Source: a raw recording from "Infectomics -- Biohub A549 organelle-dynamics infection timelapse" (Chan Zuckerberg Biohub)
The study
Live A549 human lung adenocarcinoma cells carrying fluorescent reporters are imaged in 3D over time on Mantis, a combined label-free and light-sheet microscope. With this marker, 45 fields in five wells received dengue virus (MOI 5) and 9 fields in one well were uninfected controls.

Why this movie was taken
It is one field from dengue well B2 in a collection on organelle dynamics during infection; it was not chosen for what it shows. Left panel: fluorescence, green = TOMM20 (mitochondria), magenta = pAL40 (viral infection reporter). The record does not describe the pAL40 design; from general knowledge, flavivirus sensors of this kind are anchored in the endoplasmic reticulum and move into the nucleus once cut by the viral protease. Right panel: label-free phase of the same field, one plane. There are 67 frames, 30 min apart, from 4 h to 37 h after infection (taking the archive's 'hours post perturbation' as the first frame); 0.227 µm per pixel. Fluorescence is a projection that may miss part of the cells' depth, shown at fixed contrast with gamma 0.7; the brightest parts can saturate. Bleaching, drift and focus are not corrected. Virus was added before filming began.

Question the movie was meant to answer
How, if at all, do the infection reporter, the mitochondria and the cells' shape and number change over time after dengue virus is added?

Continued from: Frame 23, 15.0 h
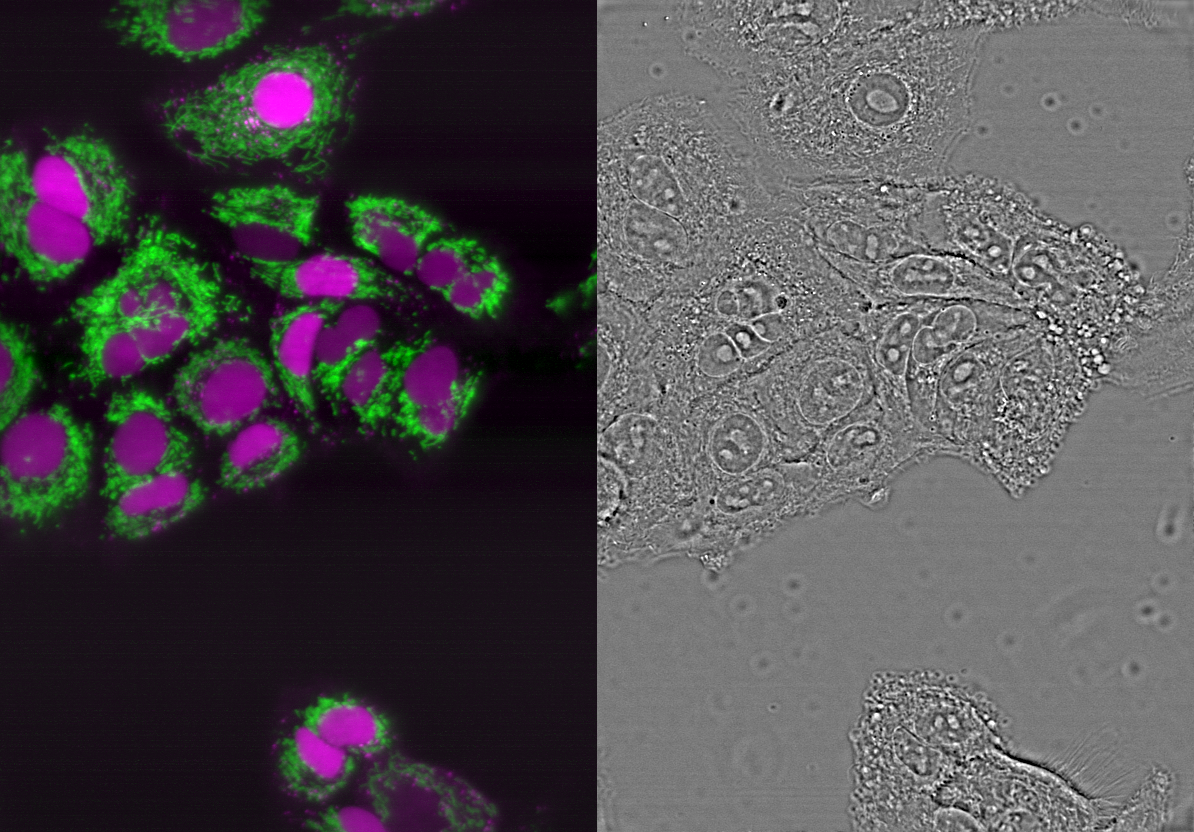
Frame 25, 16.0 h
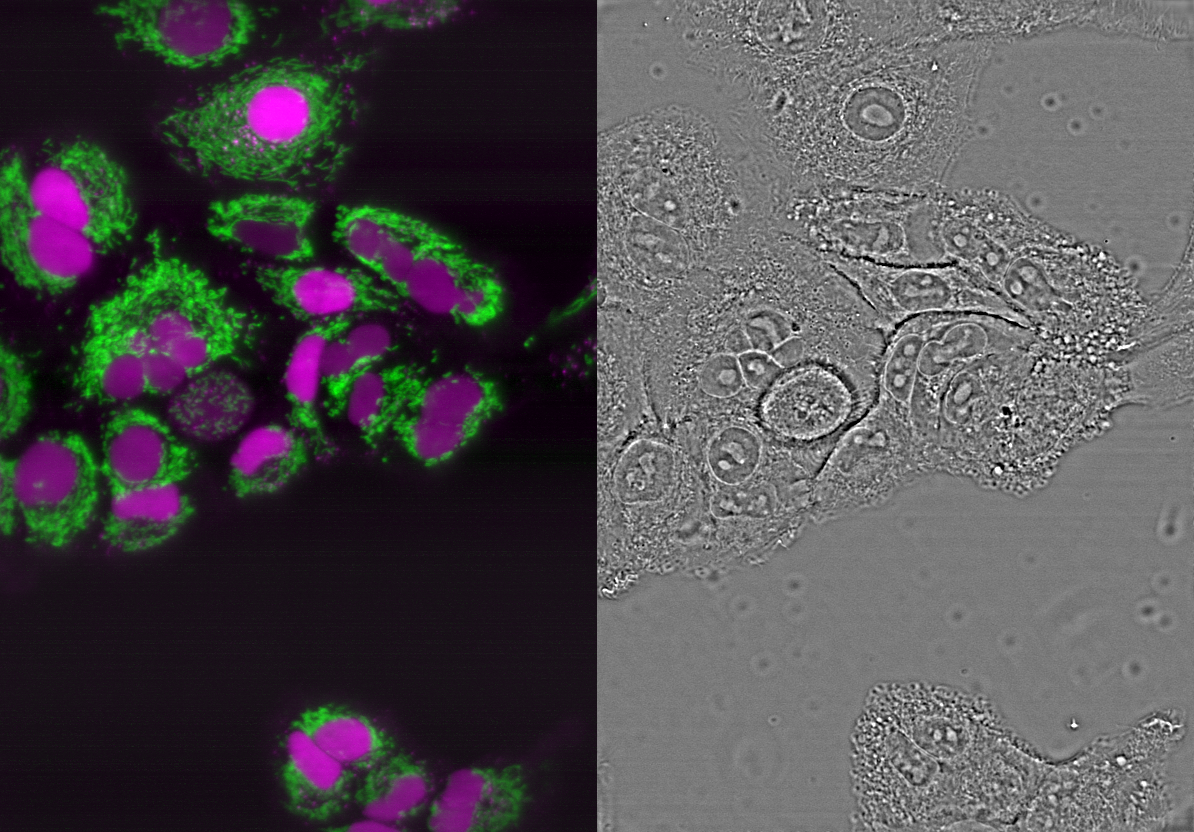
Cell division continues in cells that already hold nuclear pAL40. In the lower group, the contracted cell was indeed in mitosis, as the last note suspected: by 15.5 h it had become two round daughters, and by 16.0 h both are re-spreading with TOMM20-labelled mitochondria and reporter-filled nuclei. This repeats the quick re-import seen after the earlier division, so again need not mean new cleavage.

In the island, a cell with moderate nuclear pAL40 is still flat at 15.5 h but a sphere by 16.0 h, its reporter diffuse and its mitochondria scattered as short pieces. It is probably in mitosis, with its nuclear envelope open.

The left pair's lower nucleus keeps gaining pAL40 and approaches its partner, while the upper island nucleus stays dim but well above its own cytoplasm, as expected for a low expresser. In the large neighbouring cell, several nuclei or lobes share similar weak reporter, as expected for one cytoplasm. Non-mitotic mitochondria stay networked, and the strongest responder's threads persist without clearly lengthening.

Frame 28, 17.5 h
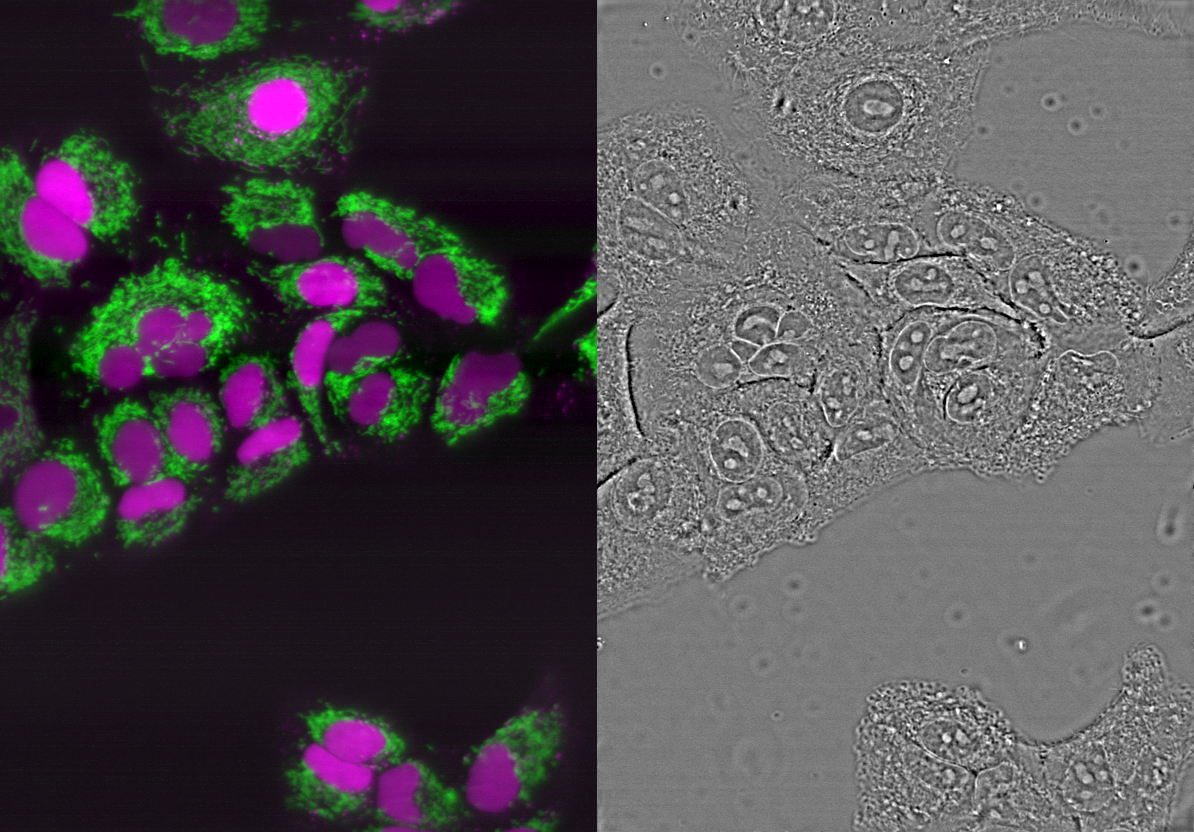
The island keeps proliferating while pAL40 keeps accumulating in nuclei. The sphere was indeed mitotic: by 16.5 h it had cleaved into two small round daughters with mostly dispersed reporter, one already concentrating it centrally. By 17.0 h both nuclei were filled, and by 17.5 h the daughters lay flat among their neighbours. This third quick recovery again fits re-import of soluble reporter rather than a burst of new cleavage. Their TOMM20-labelled mitochondria passed from scattered pieces to perinuclear networks, as expected after mitotic fission.

The left pair's lower nucleus has reached about two-thirds of its partner's signal, so its later start is still visible. The upper island cell's nucleus stays dim yet stands clearly above its cytoplasm, so it differs mainly in the amount of reporter.

At the island's right edge, the surface blebs subside and the margin smooths as cells stay attached, further evidence that blebbing there was reversible. Non-mitotic mitochondria remain networked, with no consistent infection-linked change.

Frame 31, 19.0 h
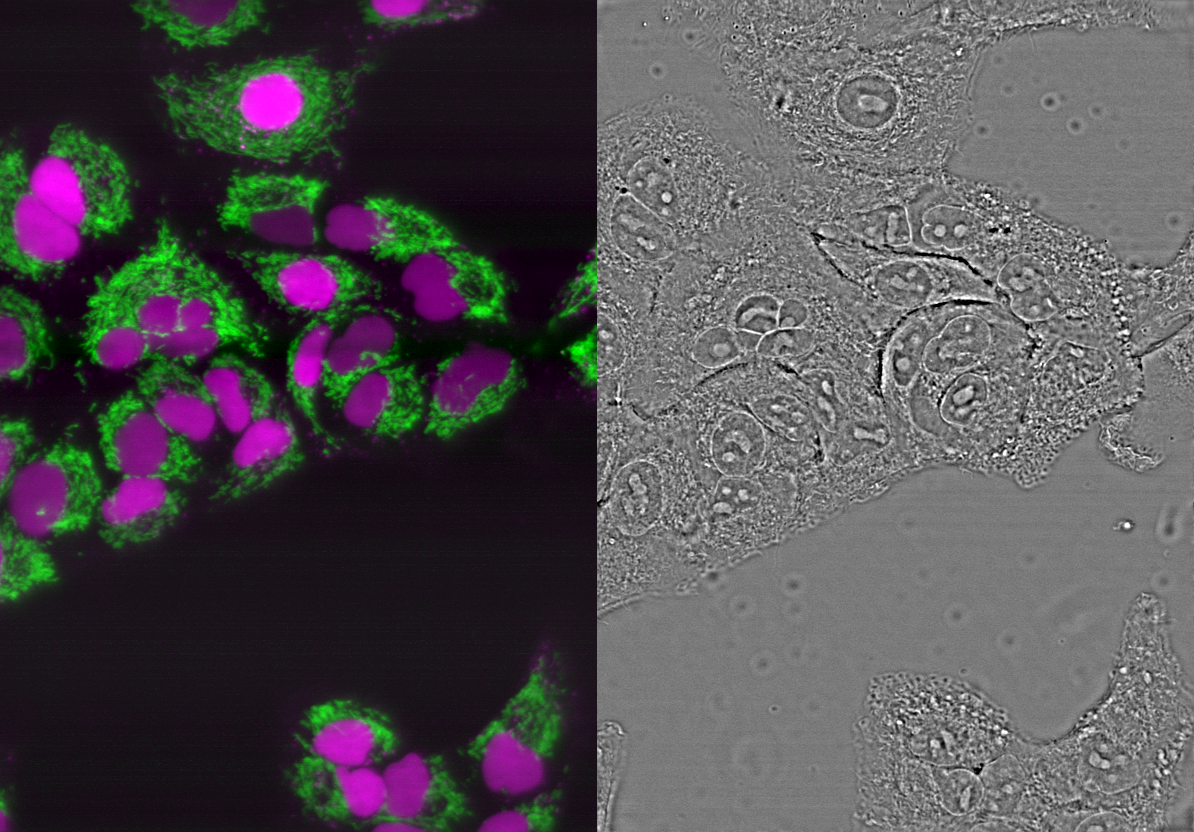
The cells mostly move and reshape in this interval, with no visible division and little further rise in nuclear pAL40. The left pair's lower nucleus reaches roughly three-quarters of its partner, and the upper island nucleus remains dim but filled. This apparent plateau could mean that reporter cleavage and import are balanced by turnover, or that bleaching hides a slow gain; the strongest responder's nucleus is saturated and cannot show a rise. It does not show that viral replication has stopped.

The large cell with several nuclei or lobes draws its mitochondria into a pointed, triangular array between 17.5 and 18.5 h. In the upper-right island cell, the nucleus shifts clear of the network, leaving mitochondria mostly on one side. Both changes probably reflect cytoskeletal repositioning during crawling and crowding.

In the lower group, the outer cell lengthens its protrusion and mitochondria extend into it, so motility and organelle transport persist. Thin TOMM20-labelled strands still thread between the large cell's nuclear lobes, and non-mitotic networks show no general fragmentation.

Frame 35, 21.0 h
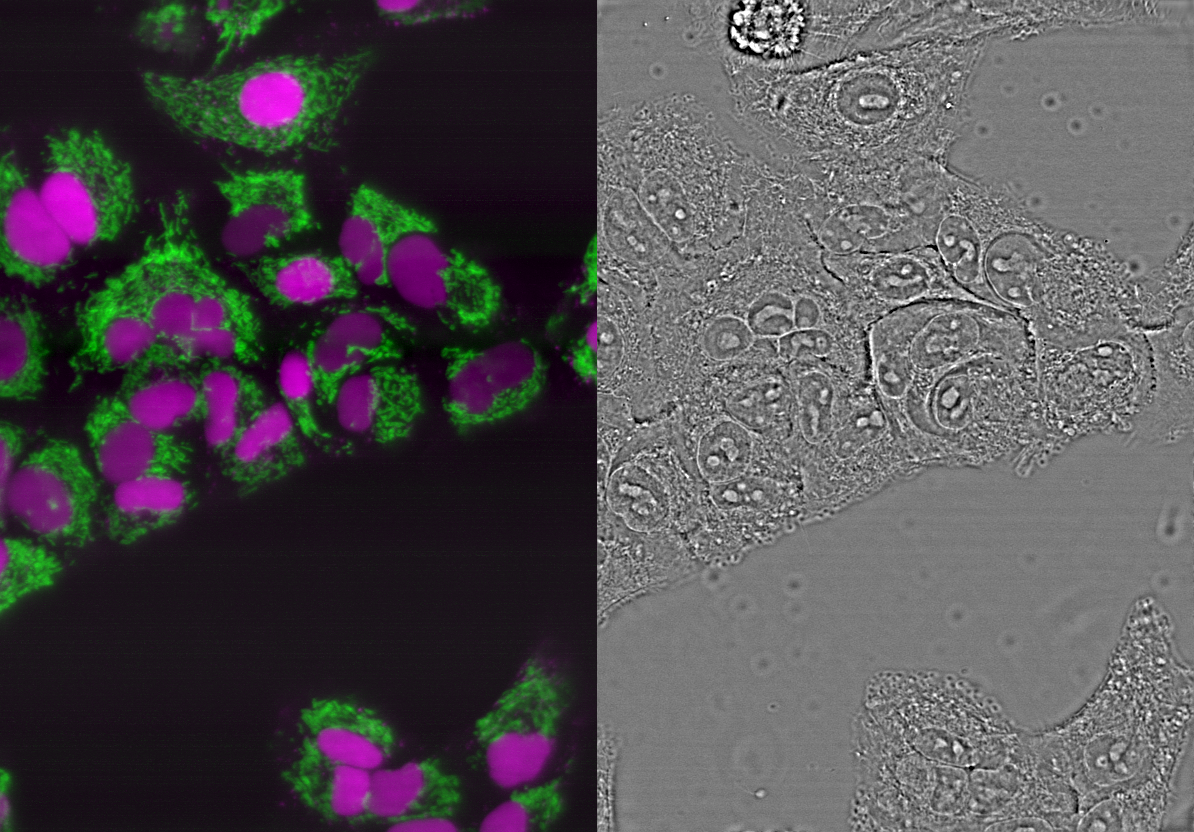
One cell at the upper edge of the field is collapsing, the strongest candidate for cell death so far. Next to the strongest responder it is flat with networked mitochondria at 19.5 h; by 20.0 h it has pulled back on retraction fibres, and by 20.5 h it is a compact, heavily blebbed, granular sphere that persists at 21.0 h, with only dim, hazy TOMM20 and little pAL40. Blebbing at this scale suggests apoptosis. Its nucleus had held modest pAL40, brighter than its cytoplasm, before the collapse, so it was probably infected; one cell cannot show that infection killed it. Earlier blebbing cells recovered, and a rounded cell may partly leave the imaged depth.

The strongest responder meanwhile draws into a wedge and extends a tip toward the collapsing cell, probably spreading into vacated space.

In the island, the narrow cell's nucleus shortens from a crescent to a compact oval while its mitochondria trail behind, probably through squeezing by neighbours. Nuclear pAL40 shows no clear further rise. Attached cells keep networked mitochondria, and no division is visible.

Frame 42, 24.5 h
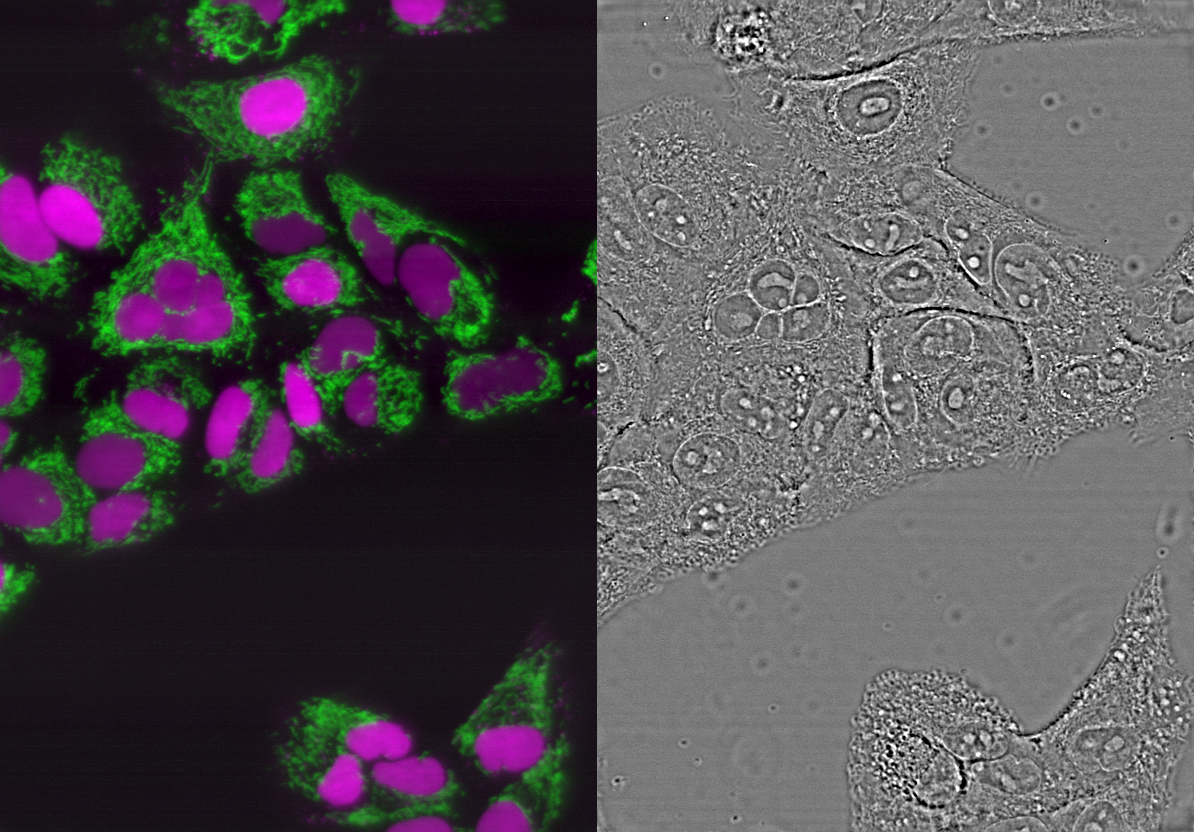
The dying cell at the field's upper edge is probably breaking down. Its blebbed sphere becomes ragged from 21.5 h and shrinks to a small granular remnant by 24.5 h without re-spreading, which strengthens the case for death but does not by itself tie it to dengue.

In the lower group, one of the lone cell's two daughters turns coarser and more granular from about 23 h, with a sharp contracted boundary beside its nucleus by 24.5 h. It and its overlapping sister still hold reporter-filled nuclei and TOMM20-labelled mitochondria, so stress, vesicle build-up or early rounding are all possible.

The large cell gathers its nuclei or lobes into a tight cluster while its mitochondria form a taller triangle, ending in a thin strand toward the strongest responder. This gradual change probably reflects microtubule-guided polarization. Its nuclei gain a little pAL40. The upper island nucleus stays dim but several-fold above its cytoplasm, so cells differ mainly in how bright the reporter is, not in whether it has entered. The narrow cell's nucleus lengthens again, so its earlier compaction was reversible. Most mitochondria stay networked, and no division is visible.

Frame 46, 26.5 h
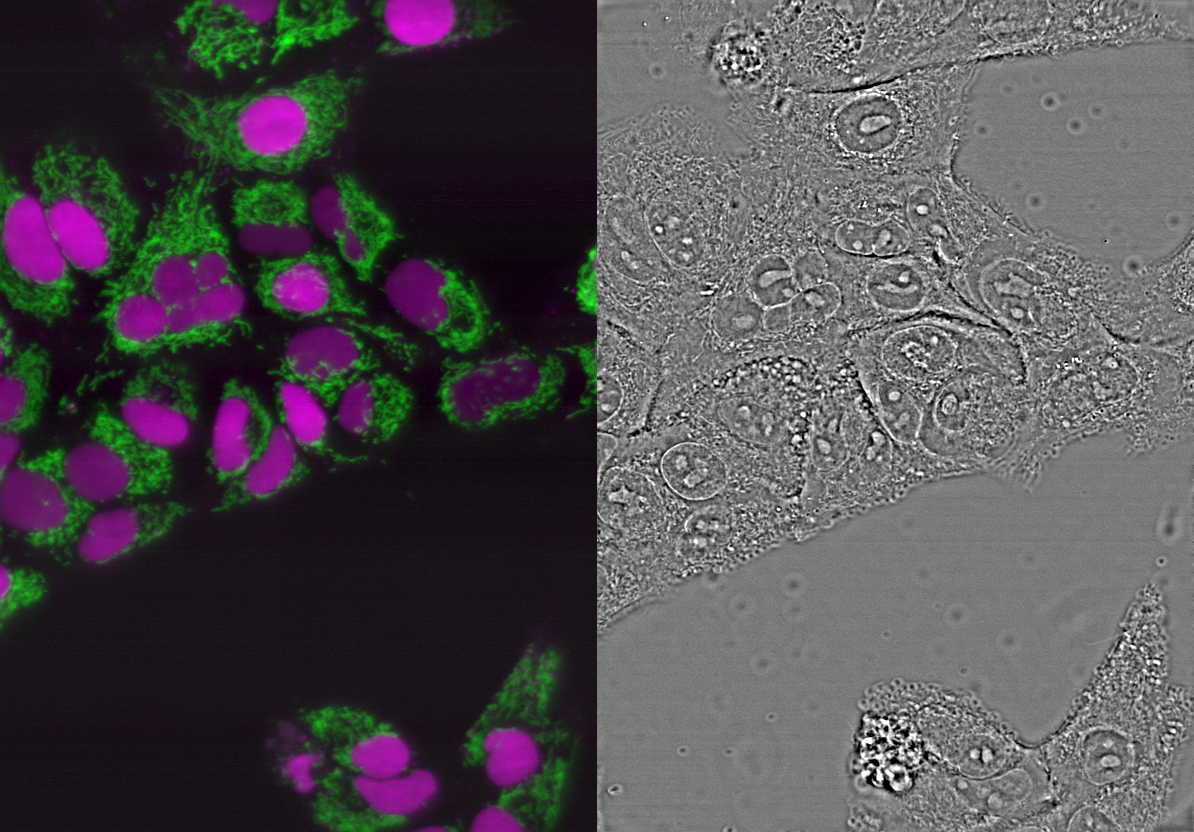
In the lower group, one of the lone cell's daughters is dying, which settles the last note's uncertainty in favour of lethal stress over mitotic rounding. It still has an intact, reporter-filled nucleus at 25.0 h, but its cytoplasm is coarsely granular. By 25.5 h it collapses into a blebbed mass, its TOMM20 network is largely lost and pAL40 shrinks to a dim patch with surrounding haze, probably as the nuclear envelope fails. At 26.5 h pAL40 remains in small irregular clumps, fitting apoptotic fragmentation. This is the clearest death so far after strong nuclear reporter entry, so dengue is plausible, but its sister and other reporter-filled neighbours stay attached with networked mitochondria.

In the island's lower row, one flat cell accumulates bead-like vesicles along its margin, possibly stress, though it keeps its mitochondria and nucleus. The upper-right island cell's nucleus narrows between bands of mitochondria, probably squeezed during crawling. The large cell's lobes loosen, and the upper island nucleus stays dim but filled.

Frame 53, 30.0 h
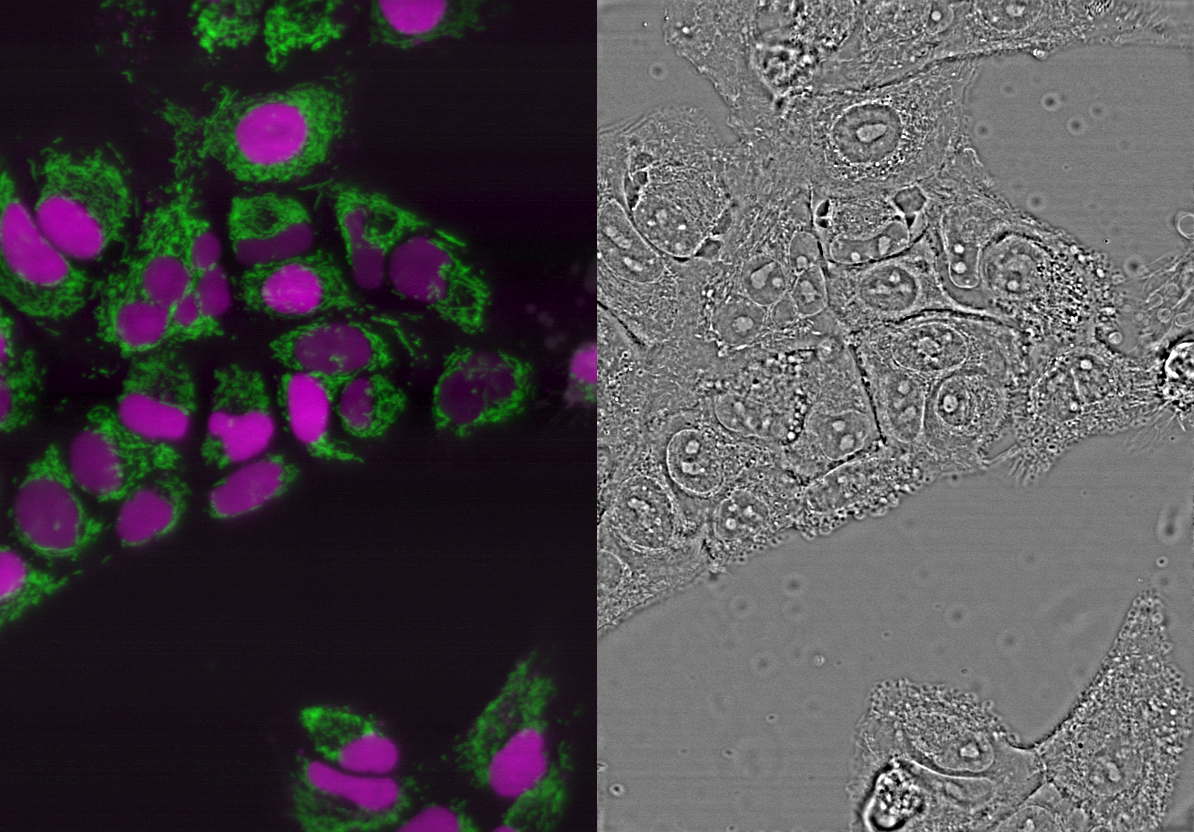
Cell loss continues at the island's margins, while most cells with reporter-filled nuclei remain alive and attached. In the lower group, the dying cell's blebbed mass condenses into a compact body by 28.0 h, and its pAL40 shrinks and is gone from view by 30.0 h, probably through leakage or displacement of the remnant, which still sits against its neighbour. At the island's far right, another cell collapses by 29.5-30.0 h into a refractile body with concentrated pAL40 and little TOMM20, probably another death after reporter expression. Much of it lies outside the field, so its earlier nuclear reporter is unknown.

Clear compartments appear in phase: a cluster in the upper-edge cells from about 27 h, then a ring around one cell of the left-hand pair from 28.0 h and pockets at the corners of the upper island cell by 29.0 h. The left-hand ring has largely closed by 30.0 h with mitochondria and nucleus intact. They could be gaps from weakening adhesion or local retraction, though vacuoles could look similar. In the lower row, one nucleus is pressed into a heart shape as its neighbour swings outward along the free edge. The vesicle-laden cell stays attached.

Surviving mitochondria remain networked. Nuclear pAL40 no longer rises and dims in the strongest responder, which bleaching, turnover or slower synthesis could all explain.

